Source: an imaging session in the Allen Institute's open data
# In one mouse's visual cortex, stripes silence many of the busiest cells and the top of layer 2/3 favours coarse patterns

High-contrast moving stripes are the classic way to excite visual cortex. In this mouse they barely raised the total. Averaged over all the stripe patterns shown, the summed activity of 838 excitatory neurons was only 1.2 times its level in the grey gaps between them. What changed was which cells were active. Half the cells answered a few favourite patterns, while nearly a fifth, including seven of the ten most active, largely shut down until the stripes went away. Fast, coarse stripes pushed the total below its grey-screen level at three of four sites, and those same stripes made the running mouse brake.

The cells also differed over a short step in depth. Those near the top of layer 2/3 were quieter than those about 100 micrometres (µm) below, and they preferred coarser stripes. Both differences ran the same way at all four sites.

## The circuit and the experiment

Signals from the eye reach primary visual cortex through the thalamus and arrive most densely in layer 4. Layer 2/3, just above, combines this input with signals from neighbouring cortex and sends the result to other cortical areas. Its excitatory cells are held in check by several kinds of inhibitory interneuron, none of which was recorded here.

The animal was a 16-week-old female whose upper-layer excitatory neurons, marked by the gene Cux2, made the calcium indicator GCaMP6f. She was head-fixed on a disc and had no task. She ran about half the time, typically near 40 cm/s. For 68 minutes a two-photon microscope imaged four sites in primary visual cortex, each 400 µm across, about 9.5 times a second. Each site had an upper plane at 130–150 µm (442 cells in all) and a lower plane at 230–258 µm (396 cells).

For ten minutes, small striped patches flashed at 81 positions. These located each cell's receptive field, the part of the scene it responds to. The four sites looked at different parts of the screen, roughly 20 to 50 degrees apart. Then came 1,500 large drifting gratings, each lasting one second and followed by 1.25 seconds of grey. They combined four orientations, each drifting one way only, five stripe sizes from coarse to fine (0.02 to 0.32 cycles per degree) and five drift rates (1 to 15 cycles per second, or Hz).

"Activity" below means firing inferred from clear calcium transients, those that stand out from the glow of surrounding tissue. It mostly reflects bursts and misses many single spikes. "Grey" means the gaps between gratings. Bands and bars in the figures show standard errors.

Some results were as expected. Gratings drove 416 cells, meaning that these cells told the patterns apart better than chance and responded to their favourite again on separate trials. Responses began about 0.1 seconds after onset. The typical driven cell ignored stripes at right angles to its favourite, and 46% preferred the slowest drift.

## The top of the layer is quiet

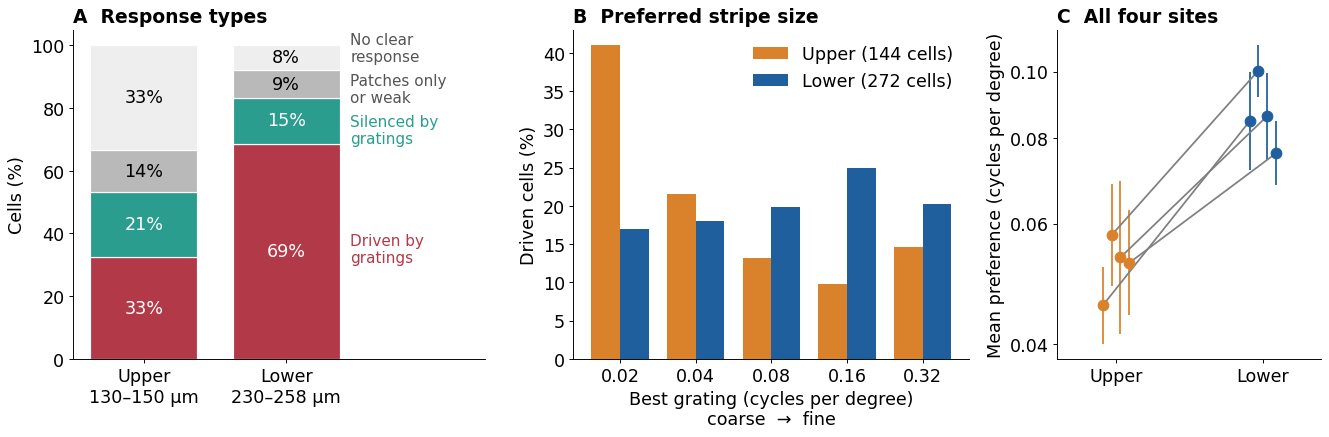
Gratings drove 69% of lower cells but only 33% of upper cells (panel A). The median lower cell produced 79 clear transients in the session, and the median upper cell 24. During any one grating, about 4% of lower cells and 1% of upper cells were active. Upper cells were dimmer, but the gap remained between cells of equal noise or equal brightness. It narrowed, without closing, when small fluctuations were counted as well.

A third of upper cells showed no clear response to anything, against 8% of lower cells. These upper cells were mostly quiet, with a median of five transients in over an hour. The unresponsive lower cells were more active, with a median of 26. "Unresponsive" is a statement about bursts: in their small fluctuations, 80 of the 178 unresponsive cells show some preference among gratings. Others may need natural scenes or directions of motion that were never shown.

One study found that responsiveness nearly doubles from superficial layer 2 to layer 4 (O'Herron and colleagues, 2020). Another found larger responses lower in layer 2/3, though a similar share of responsive cells. It also showed that lower cells receive more input from layer 4, while upper cells depend more on their own layer (Weiler and colleagues, 2022). Weaker ascending drive is therefore a plausible reason that upper cells here so rarely burst.

## Upper cells prefer coarser stripes

Upper cells were more than weak copies of lower ones. Among driven upper cells, 41% preferred the coarsest grating, whose light and dark cycle spans 50 degrees. Only 17% of driven lower cells did, and their preferences spread fairly evenly over all five sizes (panel B). The geometric mean preference was 0.051 cycles per degree above and 0.088 below. Upper cells thus favoured stripes about 1.7 times as wide. A quarter of them chose the single coarsest and slowest combination, against 9% of lower cells. Preferred drift rates were otherwise much alike.

The shift had the same sign at all four sites (panel C), although it was statistically secure on its own at only two. The two planes at each site were recorded at the same instant and looked at nearly the same part of the screen, so neither arousal nor position in the visual field can account for it. It appeared during running and rest, in both halves of the grating sequence, and after allowing for how active each cell was. It was not significant among the most active cells. Because so many upper cells chose the coarsest grating on offer, their true optimum may be coarser still.

The cause is unknown. One guess is that upper cells sum their input over a wider stretch of cortex, which fits the wider horizontal reach of their excitatory input reported by Weiler and colleagues. Another is that they are strongly inhibited by anything that fills their surround with edges. A very coarse grating passes over a receptive field almost like a single broad bar, and might escape that inhibition.

## Gratings switch off many of the most active cells

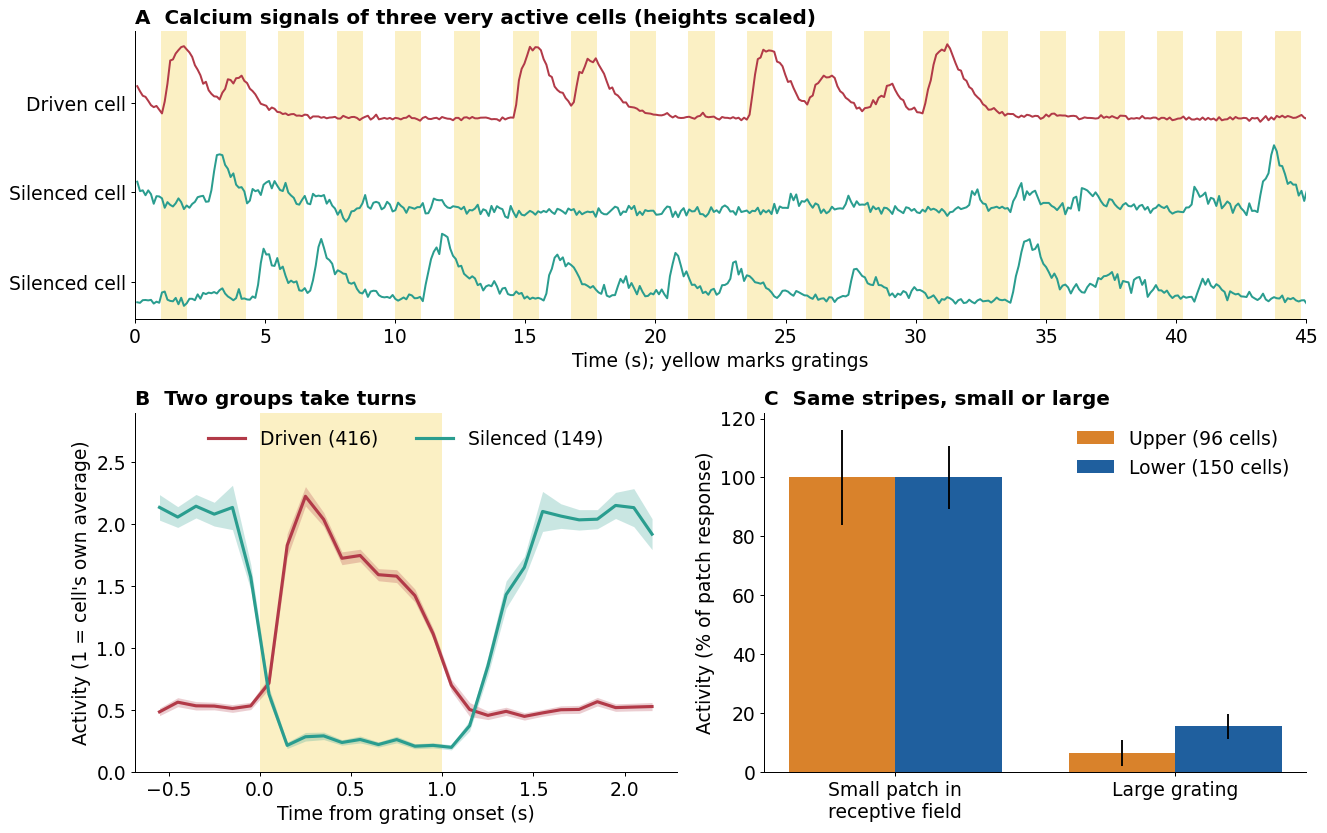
Gratings silenced 149 cells, 18% of the population, in the sense that these cells were reliably less active during gratings than during grey. Their calcium rose in the gaps and fell when the stripes returned (panel A). The median cell dropped to a tenth of its grey-screen activity, or to about a third if small fluctuations are counted. Cells identified on half the trials dropped just as far on the other half. Their fluorescence began to fall within about 0.1 seconds and lost about two thirds of its height by the end of the grating. Activity was halfway back about 0.3 seconds after the grating ended (panel B, where blurring in time makes the fall seem to start early).

These cells supplied 65% of all activity during grey and only 8% during gratings. They included about 40 of the 100 most active cells, and made up roughly 15 to 20% of cells at either depth. Of cells with at least 100 transients, 57% were silenced in the upper planes and 23% in the lower, but only because busy driven cells were scarce above. On balance, gratings took the upper planes to 0.9 times their grey level and the lower planes to 1.3.

The silencing was broad. Every combination of stripe size and drift rate cut the group's activity by more than half, although about a third of the cells still answered a particular grating. Silencing was deep during both running and rest.

Their firing in the gaps was not simply a rebound. During the opening patch sequence, before any large grating had appeared, the median cell was already firing at about 80% of its later grey-screen rate. A minority did carry a trace of what had just ended. In 38 of the 149 cells, activity in the gap depended on which grating had preceded it. Only two showed a dependence on the grating still to come, which is the chance level.

The gaps were probably too short for the circuit to recover. In the single blank minute that ended the session, the summed activity of all cells rose to twice its level in the gaps, well above its average during gratings.

In other work, high-contrast gratings suppress many interneurons that express vasoactive intestinal peptide (VIP) and excite those that express somatostatin. VIP cells normally restrain somatostatin cells, which in turn inhibit excitatory cells (Millman and colleagues, 2020). A grating could therefore swing the circuit toward inhibition and shut down excitatory cells that were already active. That study found such suppression to be rare in Cux2 cells, but the difference may be one of sensitivity. The slow grating it used cut the silenced group here to a quarter, yet the 60 trials of that grating alone revealed fewer than ten silenced cells.

## Small patches succeed where large gratings fail

Patch position mattered to 246 cells, and 216 of them responded more to a patch in their receptive field than to a large grating with the same stripes and drift rate. Over the same quarter-second, the large grating evoked only 12% as much activity: 7% in upper cells and 16% in lower cells (panel C of the figure above).

Cells chosen for having a receptive field will naturally favour patches. Yet across all cells, with patches simply placed where each site was looking, the large grating still evoked only 46% as much. Patches came first and were timed differently, so rapid adaptation could contribute, but the gap was already full-sized in the first quarter of the grating sequence.

Even some silenced cells could be excited. About 27 of them had a receptive field in the expected place, where a patch more than doubled their activity. For these cells the same stripes were excitatory when small and suppressive when large. This looks like surround suppression, which other work traces partly to somatostatin interneurons that pool excitation from across layer 2/3 (Adesnik and colleagues, 2012). Surround suppression and silencing may well be two views of the same inhibition, though this session could not test that.

## Fast, coarse stripes quiet most sites and make the mouse brake

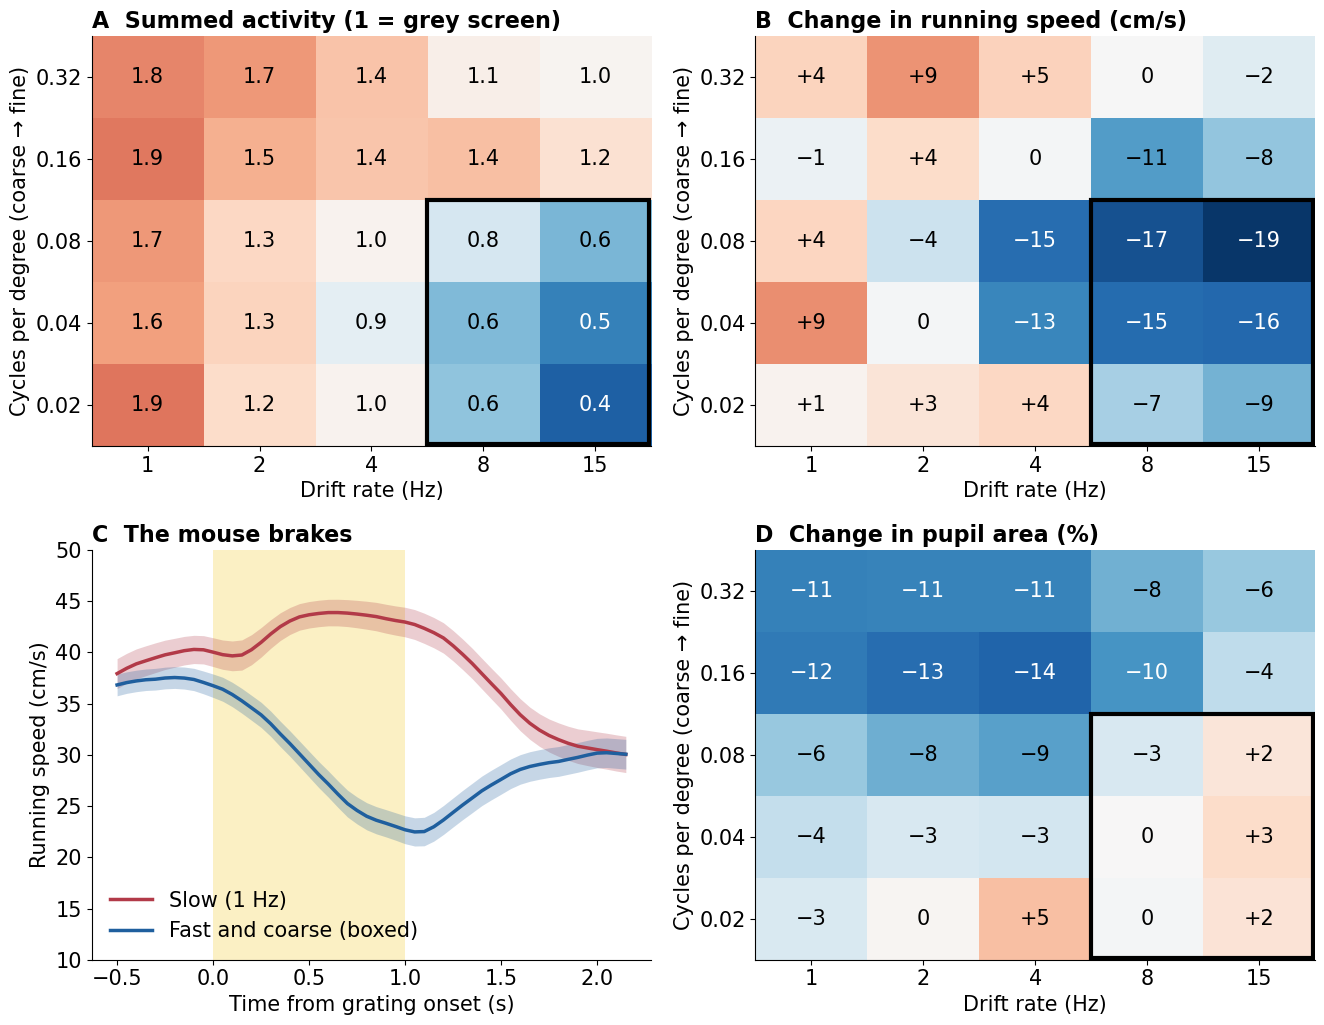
Because silencing was broad and excitation favoured slow motion, the population total fell steeply with drift rate (panel A). Gratings drifting at 1 Hz raised it to 1.8 times the grey level. Fast, coarse gratings, moving at 100 to 750 degrees per second and boxed in the figure, lowered it to 0.57 times. The fall came from the silenced cells, as the remaining cells still rose modestly. Three sites fell to between 0.29 and 0.50. The site that looked highest on the screen went the other way and rose to 1.6.

The mouse plainly saw these gratings. When one appeared while she was running, she slowed by 14 cm/s on average within about a second, whereas slow gratings sped her up by 3 cm/s (panels B and C). The two speed curves parted about a quarter of a second after onset. She came nearly to a stop on 20% of fast, coarse trials and on under 3% of slow ones. The braking did not fade over the hour.

Slowing down could itself lower cortical activity, but it is not the explanation. When the mouse stood still throughout, fast, coarse gratings reduced the total to 0.46 of its grey level. Across the 25 combinations of size and drift rate, less activity at rest went with harder braking during running (rank correlation 0.81), although the coarsest, fastest grating quieted the cortex most and slowed her only moderately. The pupil followed a different rule. It shrank by about 10% in area for fine stripes and hardly changed for the fast, coarse ones (panel D), so a loss of light to the retina does not explain the fall either.

A stimulus can thus affect the animal strongly while lowering the total output of these cells. In other work, a flash of light halts a running mouse through a projection from layer 5 of visual cortex to the superior colliculus in the midbrain (Liang and colleagues, 2015). A reasonable guess is that fast motion reaches the brakes through that pathway or directly from the retina, while also recruiting inhibition in layer 2/3. The few cells here that preferred these gratings, 41 of the 416 driven, could also play a part. Nothing in the session shows that quieting the cortex causes the braking.

## Running boosts responses, perhaps most after a long rest

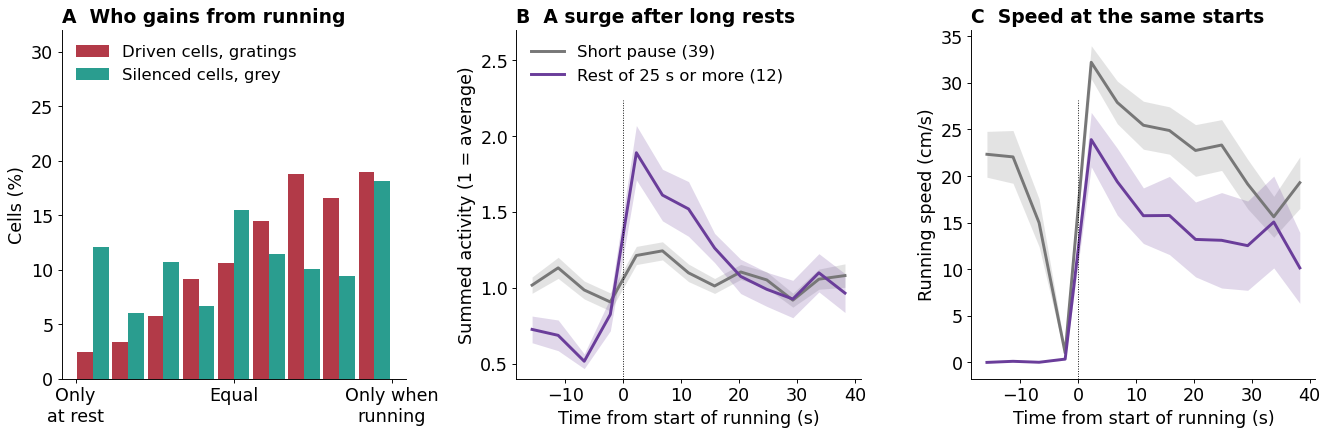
Running multiplied the grating response of the median driven cell by about 2.3 (1.5 if small fluctuations are counted), in line with the well-known effect of locomotion (Niell and Stryker, 2010). It significantly boosted 175 driven cells and weakened 36. The eye sat in a different position during running, but the boost survived when eye position was similar. The grey-screen activity of silenced cells behaved differently. Its median gain was only 1.1, with 46 cells going up and 31 going down (panel A), although their summed activity rose 1.6-fold. The typical driven cell gained nothing during grey. Running therefore favoured responses to stripes over the activity between them, consistent with reports that its effect depends on visual context (Pakan and colleagues, 2016).

The boost also depended on what the mouse had just been doing. After 12 rests of at least 25 seconds, summed activity in the first nine seconds of running reached 1.75 times its average. After 39 shorter pauses it reached 1.2, the ordinary running level (panel B). The mouse actually ran more slowly after long rests, 22 against 31 cm/s (panel C), and her pupil reached the same size, though from a smaller start. The surge was clear at three sites and slight at the fourth. It faded over 20 to 30 seconds, even counting only moments when she was still running. Nearly silent cells did not brighten, which argues against movement of the brain as its source.

With so few long rests, and a 25-second boundary chosen after the fact, this result is tentative. It suggests that the circuit responds to a change of state as well as to the state itself. A pulse of noradrenaline or acetylcholine on rousing could do this, as could recovery from adaptation during rest.

## Neighbours have little in common

Driven cells lying side by side were barely more alike than distant ones. A cell's profile across the 100 gratings correlated at 0.70 with its own profile on other trials. It correlated at only 0.07 with cells within 25 µm, 0.04 with cells 25–50 µm away and 0.03 with cells beyond 200 µm. Shared trial-to-trial fluctuations were similarly small, 0.03 to 0.04 for the closest pairs and about 0.01 for the rest. The excess at the shortest range could be light spilling between touching cells. No cell appeared in both planes of a site.

Driven and silenced cells were intermingled. This suggests that a cell's preferences come mostly from its particular connections, with little contribution from its immediate neighbourhood.

## A few exceptional cells

One lower cell behaved like a detector of running through an empty scene. It fired in 59% of grey gaps when the mouse ran and in 6% when she stood still. Gratings cut it to 3% of its grey-screen activity, with one exception: the finest, fastest grating left it at 95%. That pattern may be close to invisible for the inputs that inhibit it. Another lower cell announced the end of a grating, and fired more than five times as much after medium stripes as after the coarsest.

One whole plane also stood apart. It was the lower plane at the site where fast gratings raised activity. It held only 46 cells, about a third larger in cross-section than other lower cells. Just one was silenced, and as a group they responded as well to large gratings as to patches. They may be a different population, or lie at a different laminar level than their nominal depth implies. The depth differences described above hold without that site. Still, these are four small samples from one animal, and the balance between driven and silenced cells differed sharply among them: gratings took single planes to anywhere from a third of their grey level to more than three times it.

